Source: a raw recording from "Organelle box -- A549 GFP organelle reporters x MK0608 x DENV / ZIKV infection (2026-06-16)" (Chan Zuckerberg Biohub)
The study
Live A549 human lung adenocarcinoma cells, each well carrying one GFP organelle marker and one mCherry virus reporter, are imaged with or without dengue or Zika virus, and with MK-0608 (an inhibitor of viral genome replication) or DMSO vehicle.

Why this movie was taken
It is one of 16 fields of well D5, Zika virus plus 30 µM MK-0608, in a collection that also has uninfected and DMSO wells for comparison. Fields of one well may overlap. Top left: GFP-TOMM20, mitochondrial outer membrane. Top right: label-free phase, one plane. Bottom left: mCherry pAL17, a Zika translocation sensor; from general knowledge, such sensors are anchored in the endoplasmic reticulum and enter the nucleus once cut by the viral protease. Bottom right: merge, GFP green, mCherry magenta. Four frames, at 0, 6, 12 and 18 h after the first; filming began a few hours after virus was added, dose not given. 0.353 µm per pixel. GFP is a maximum projection that may not span the cells' depth; fluorescence is shown with gamma 0.7 and can saturate. No bleaching, drift or focus correction was added; cells can move, divide or detach unseen between frames.

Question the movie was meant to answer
In cells given Zika virus and MK-0608, what happens over 18 h to the sensor's location, the mitochondria and the cells?

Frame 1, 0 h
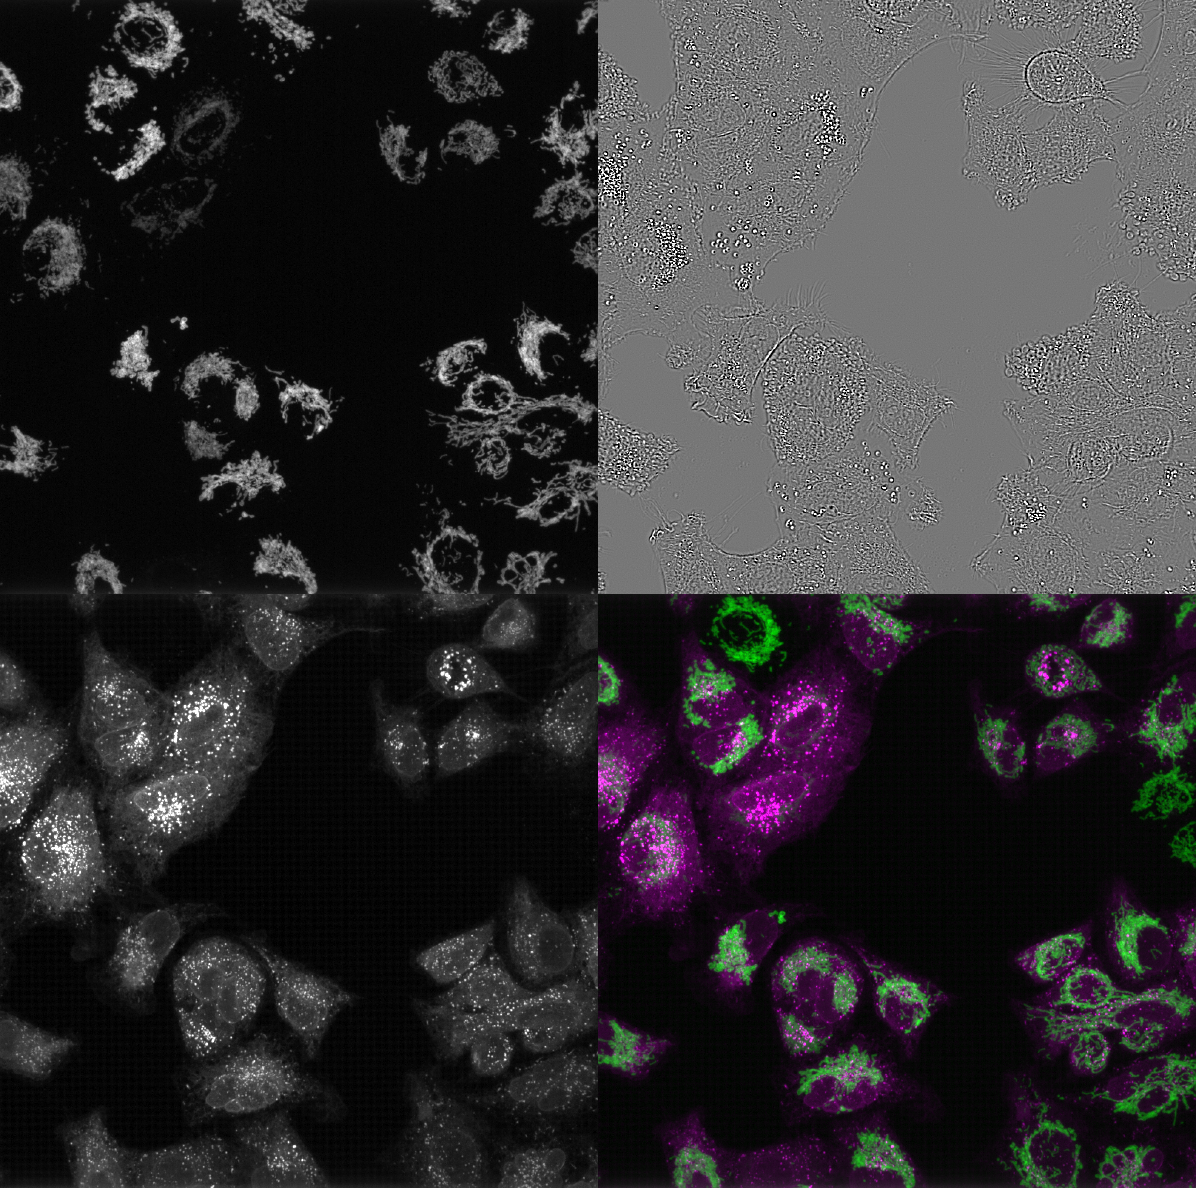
These A549 lung epithelial cells carry two reporters. GFP-TOMM20 sits in the mitochondrial outer membrane and outlines the network that supplies energy and hosts antiviral signalling. The pAL17 sensor is probably tethered to the ER, where Zika translates its polyprotein; cutting by the viral protease NS2B-NS3 should free mCherry to enter the nucleus. MK-0608, a nucleoside analogue, blocks genome copying by the viral polymerase. Incoming genomes could still be translated, but without amplification protease should stay scarce, so the test is whether nuclei remain unlit and cells healthy.

At this first time point, a few hours after virus addition, most cells are spread in islands with open substrate between them. One compact cell bristles with fine retraction fibres, perhaps rounding up or respreading. Mitochondria crowd around nuclei, as dense caps in many cells and long filaments in others, without general fragmentation. The sensor forms a cytoplasmic haze plus perinuclear puncta, probably lysosomes or autophagosomes holding acid-resistant mCherry, or sensor aggregates. Some nuclei show as faintly lit ovals, but none strongly outshines its cytoplasm, so there is no clear sign of cleavage. Expression varies: some TOMM20-positive cells have almost no sensor and cannot report infection.

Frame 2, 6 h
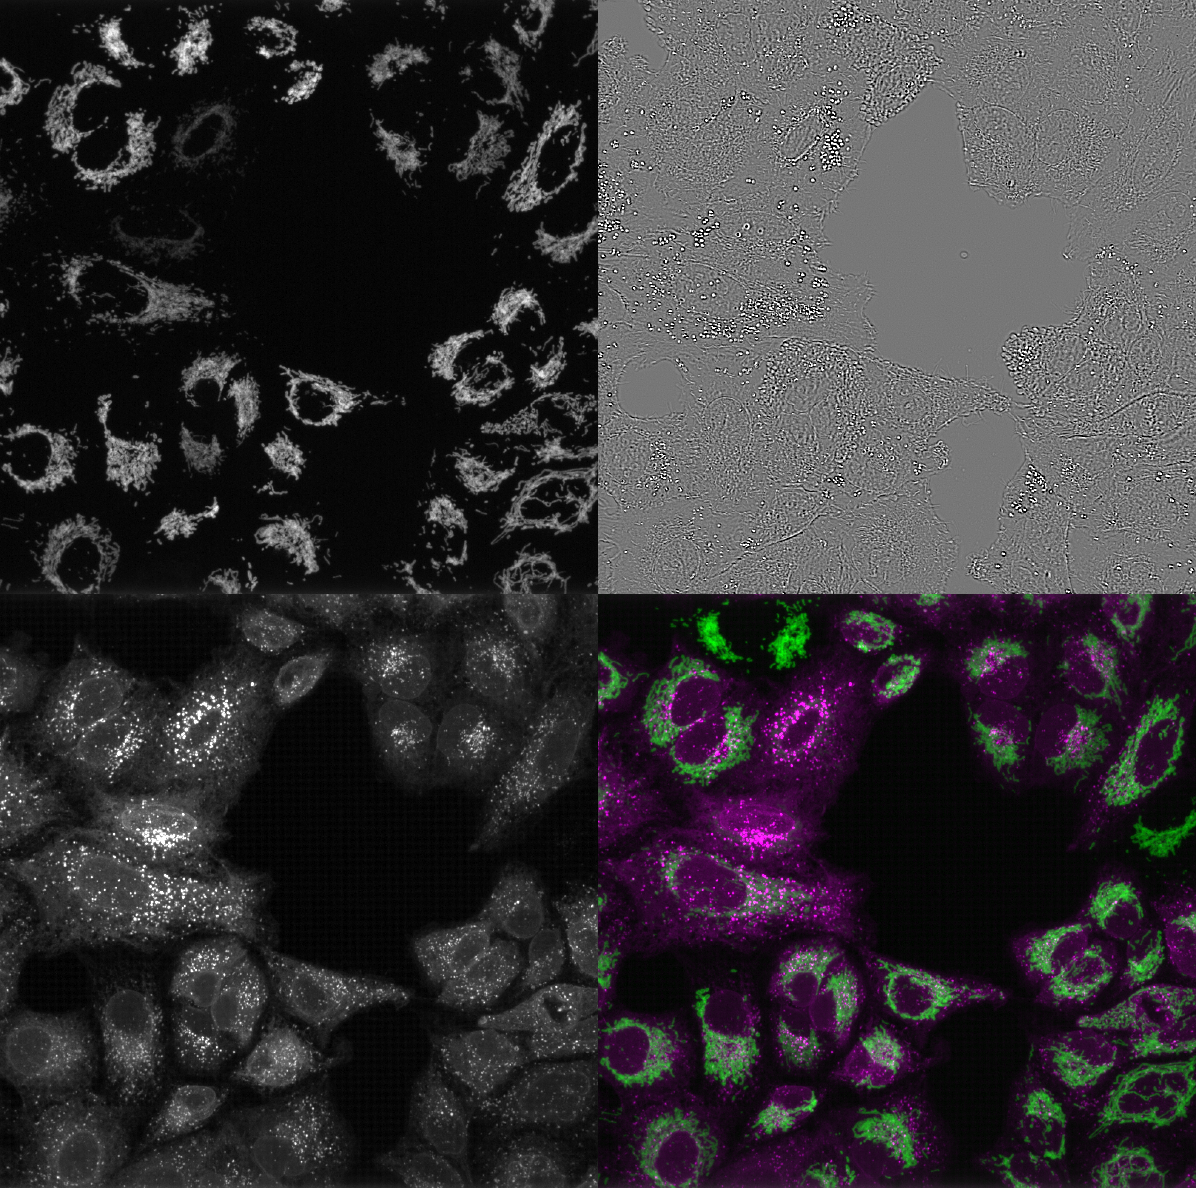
The cells are spreading, migrating and probably multiplying, with no clear sign of sensor cleavage. Islands have widened into the open substrate, and a strongly sensor-positive cell has apparently moved in from the left and elongated toward the gap, with filamentous mitochondria reaching into its leading side. A neighbour lower down has extended a process that nearly bridges two islands, with mitochondria following into its base. Actin-driven spreading and microtubule transport probably underlie these changes.

The compact, bristling cell is gone, and four flattened cells now occupy its island. This fits mitotic rounding followed by division, although respreading plus immigration is possible. Two small adjacent cells at the upper edge may also be daughters. Nearby, a sensor-poor cell whose mitochondria ringed one nucleus is replaced by two facing mitochondrial caps, probably a third division.

Mitochondria remain tubular, without widespread fragmentation. Many nuclei are clearer as smooth, faint ovals, but none outshines its cytoplasm, and uninfected cells in another well show the same ovals, so this is baseline signal. Infected cells given only vehicle are equally unlit at 6 h, so it is too early to credit MK-0608.

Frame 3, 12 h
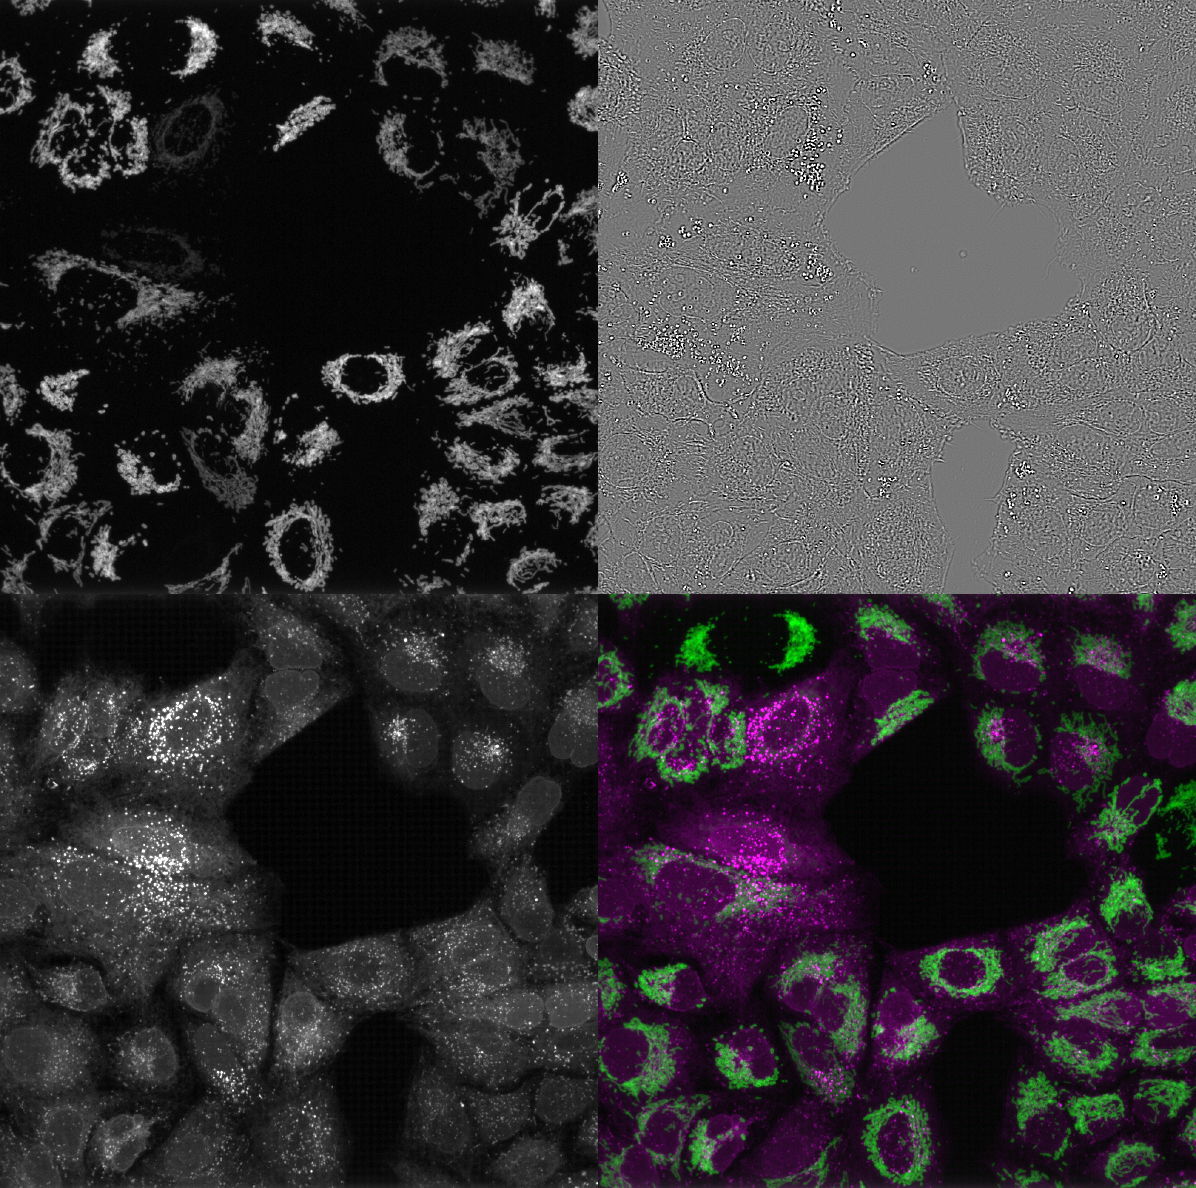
The epithelial sheet is closing its gaps while cells keep dividing. The cell that sent out a process at 6 h has moved its body into the bridge, its mitochondria now ringing the nucleus, and a broad strip of cells joins the two islands. The smooth, concave edges around the open substrate suggest tension, probably from actomyosin. The two small cells at the upper edge have flattened, with abutting nuclei and mitochondria on opposite outer sides; this strengthens, without proving, the case that they are sisters. Two puncta-rich neighbours at the upper left have become a cloverleaf of four cells, probably because both divided.

The sensor is just beginning to shift. One nucleus at the gap's right edge is about twice as bright as its cytoplasm and a right-hand pair is modestly brighter, while the upper pair is only about level. Three uninfected fields show no such nuclei at 12 h, so early cleavage by viral protease is the likely cause. An infected field given only vehicle already has many, so MK-0608 probably delays the event.

Most mitochondria remain tubular. A few cells show shorter, chunkier ones, as uninfected cells also do; no widespread collapse or cell death is visible.

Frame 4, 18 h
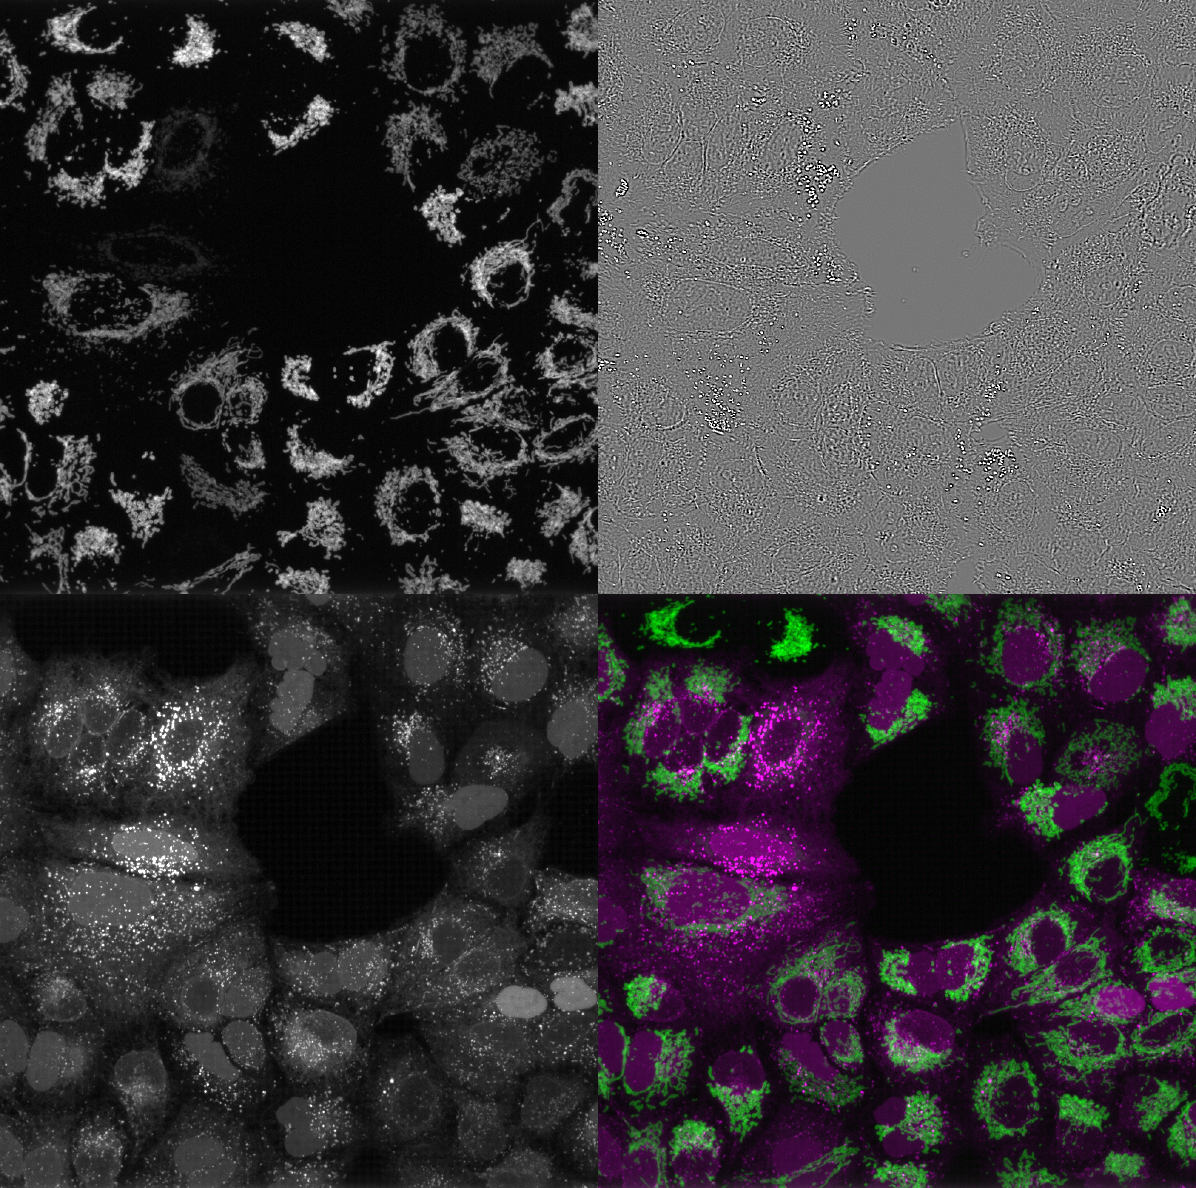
The sensor's mCherry is now plainly concentrated in many nuclei, most strikingly in two adjacent cells of the right-hand island (roughly four times their cytoplasm), a cell at the gap's right edge and the strongly expressing cell on its left. Nearby dark nuclei argue against a uniform imaging change. Uninfected wells, with MK-0608 or vehicle, show no such filling at 18 h although their cells persist and crowd, so Zika protease is the likely cause and basal processing is not. Infected cells given only vehicle reached this state by 12 h, so MK-0608 probably delays, but does not prevent, cleavage. The upper-left cloverleaf stays dark, so division alone does not light nuclei.

The upper pair's nuclei have become lobed, as are many in the infected vehicle field. Zika replication vesicles cluster on one side of the nucleus in A549 cells (PMC13288479) and may indent it.

The bridging cell has probably divided: two abutting nuclei, with a seam between them and mitochondria on their outer sides, lie where one was. Cells have nearly sealed the lower gap and narrowed the main one.

Mitochondria form long tubules in some cells, including around the brightest nuclei, and short, chunky pieces in others, so fragmentation does not simply follow sensor translocation. No death is evident.

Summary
These A549 cells report on two systems: TOMM20 outlines the mitochondria, and pAL17, probably ER-tethered, should release mCherry into nuclei when Zika protease cuts it. MK-0608 should limit genome copying and so protease supply. At 0 h the cells formed separate islands, with sensor mostly in cytoplasmic haze and perinuclear puncta. By 6 h they had spread, a compact, bristling cell had been replaced by flattened cells, probably through division or respreading, and a sensor-poor cell had probably divided. By 12 h a cell had bridged two islands, two upper-left neighbours had become four and a few nuclei were brighter than their cytoplasm. By 18 h many nuclei clearly held sensor, while some neighbours stayed dark. The bridging cell had probably divided, the lower gap was nearly sealed and the main gap had shrunk from about 4,600 µm² at 6 h to 2,800 µm². Mitochondria stayed tubular in many cells and short and chunky in others, without general collapse. No death was visible, although cells could have detached between frames.

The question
Largely answered. The sensor moves from mainly cytoplasmic at 0 and 6 h, through a rise in a few nuclei at 12 h, to clear nuclear enrichment in many, but not all, cells at 18 h. Three uninfected fields, two with MK-0608 and one with vehicle, show no comparable nuclei at any usable time, so infection, most likely viral protease, drives the shift; the drug, basal processing or division alone does not explain it. An infected vehicle field had 23 clearly lit nuclei at 12 h, against one here and five in another field of this well; by 18 h the counts were 31, 17 and 32. MK-0608 therefore probably delays cleavage without abolishing it, which fits a drug that acts when viral RNA synthesis begins (PMC4862633). Few fields and one well per condition limit how firmly the delay can be stated. Mitochondria keep mixed shapes, as in uninfected cells, and the brightest nuclei do not consistently accompany fragmentation. Cells survive, spread and probably divide across all four frames.

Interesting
1. Adjacent nuclei often share their sensor state: the upper pair, the bridging pair and the bright right-hand pair at 18 h. Sisters may inherit infection or cleaved sensor, or virus may have entered neighbours together. Trapping of sensor as nuclei reform is unlikely alone, because the cloverleaf of four probable daughters stays dark. The pairing is fairly clear, the cause uncertain; minute-scale imaging with a membrane marker and a cleavage-resistant sensor would separate these.

2. Two puncta-rich neighbours on the left diverge: the lower nucleus fills with sensor by 18 h while the upper stays darker than its cytoplasm throughout. Uninfected cells have the puncta too, so puncta and high expression are not signs of cleavage. Staining for NS3, viral RNA and LAMP1 could test infection and puncta identity.

3. A compact group in the lower-left island holds three nuclei and mitochondrial patches of unequal TOMM20 brightness. It loosens by 12 h, and at 18 h its nuclei differ in sensor: the lower one is lit while the left one stays dark. This favours tightly packed separate cells over one multinucleate cell. Confidence is moderate; confocal stacks with membrane and E-cadherin labels would tell.

